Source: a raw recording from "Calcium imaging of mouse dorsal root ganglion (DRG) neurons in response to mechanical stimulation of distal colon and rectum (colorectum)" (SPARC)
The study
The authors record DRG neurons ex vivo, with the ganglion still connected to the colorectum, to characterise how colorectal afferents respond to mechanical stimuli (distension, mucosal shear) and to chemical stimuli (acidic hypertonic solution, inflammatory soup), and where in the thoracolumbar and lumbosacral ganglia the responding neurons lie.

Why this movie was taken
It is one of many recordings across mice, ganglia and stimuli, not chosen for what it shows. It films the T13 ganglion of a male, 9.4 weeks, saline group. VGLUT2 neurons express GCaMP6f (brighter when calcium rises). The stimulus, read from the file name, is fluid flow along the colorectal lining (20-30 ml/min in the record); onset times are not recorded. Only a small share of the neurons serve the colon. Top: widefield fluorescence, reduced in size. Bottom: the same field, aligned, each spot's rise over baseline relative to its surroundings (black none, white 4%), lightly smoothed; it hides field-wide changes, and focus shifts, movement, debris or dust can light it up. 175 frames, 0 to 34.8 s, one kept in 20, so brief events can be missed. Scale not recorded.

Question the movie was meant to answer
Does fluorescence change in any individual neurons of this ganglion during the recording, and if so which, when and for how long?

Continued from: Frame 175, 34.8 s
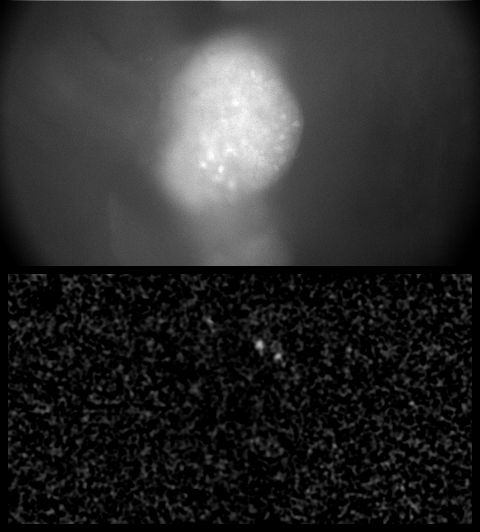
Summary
The T13 ganglion holds sensory somata whose peripheral axons serve skin, muscle and viscera, with few reaching the colorectum. Flow across the lining can excite mechanosensitive endings. Spikes that invade the soma admit calcium, which brightens GCaMP6f until the cell clears it.

Few neurons showed such activity, and never as a common volley. The first 5 s held mostly movement-like or slowly drifting changes. A midway neuron fired from about 5.4 to 9.2 s in several steps, with a small repeat near 11.6 s. An upper neuron burst at 5.4-6.8 s and again, briefly, several times, most strongly at 22.2-23.2 and 26.2-28.2 s. A soma beside the haze gave a small rise at 8.4 s, then fired from 9.6 to about 13.6 s. A mid-ganglion neuron fired briefly near 19 and 20 s and for longer at 23.2-26.2 s. From 28.0 s an upper neuron toward the free margin waxed and waned, with partial clearance at 30.8 s and a peak near 34.4 s, and a neighbour joined it from about 33.4 s. Most resolved somata, including the brightest near the trunk, gave no convincing response.

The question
Largely answered for this focal plane: fluorescence changes in about six individual sites, by 3-7% over their surroundings, and not in most visible cells. They are the midway neuron (about 5.4-9.2 s, peak 7.0 s), the soma beside the haze (9.6-13.6 s, peak 11.0 s), the upper repeat responder (first 5.4-6.8 s), the mid-ganglion neuron (main response 23.2-26.2 s, peak 25.0 s), the neuron toward the free margin (28.0 s to the end) and its neighbour (about 33.4 s to the end). These signals are soma-sized and fixed while the ganglion moves by no more than about a twentieth of a soma width, so movement does not explain them. A broad trunk-side patch (about 14.8-20 s) is probably a deeper neuron but is less certain. The upper-margin site, the hazes and the free-margin patch remain doubtful, and the sharp margin point is probably a moving fleck. Without flow timing or proof of colonic projection, the movie cannot show that shear caused any response, and brief spikes between the kept frames could be missed.

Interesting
1. In another recording of this field, probably during colorectal distension, the mid-ganglion neuron and the newcomer of the last seconds also responded, the upper repeat responder flickered again, and the trunk-side patch brightened. The midway neuron, the soma beside the haze and the neuron toward the free margin stayed flat. Colorectal afferents include a mucosal class that responds to shear but not distension, and a muscular-mucosal class that responds to both [PMC6513768]. This split would fit those classes, but spontaneous firing would too. My confidence is low to moderate. Repeated, time-stamped flow and distension with no-stimulus periods, plus retrograde labelling from the colon, would test it.

2. The upper neuron first seen at 5.4-6.8 s and the mid-ganglion neuron both fire repeatedly in the same place, whereas the midway neuron and the soma beside the haze each give one main response lasting about 4 s. Different adaptation at the endings, or different ongoing firing, could explain this. I am fairly confident of the repetition and unsure of its cause. Full-rate traces, then blocking spikes with tetrodotoxin and a blocker of resistant sodium channels, would help.

3. At 34.8 s two close upper neurons are active together. They could share input or meet by chance. Coupling through satellite glia is less likely: dye coupling between DRG neurons and satellite glia was absent in 3-month-old mice and appeared with age [PMC9916822], and in the other recording the second neuron responded without the first. My confidence is moderate. Stimulating one cell with and without a gap-junction blocker would test it.

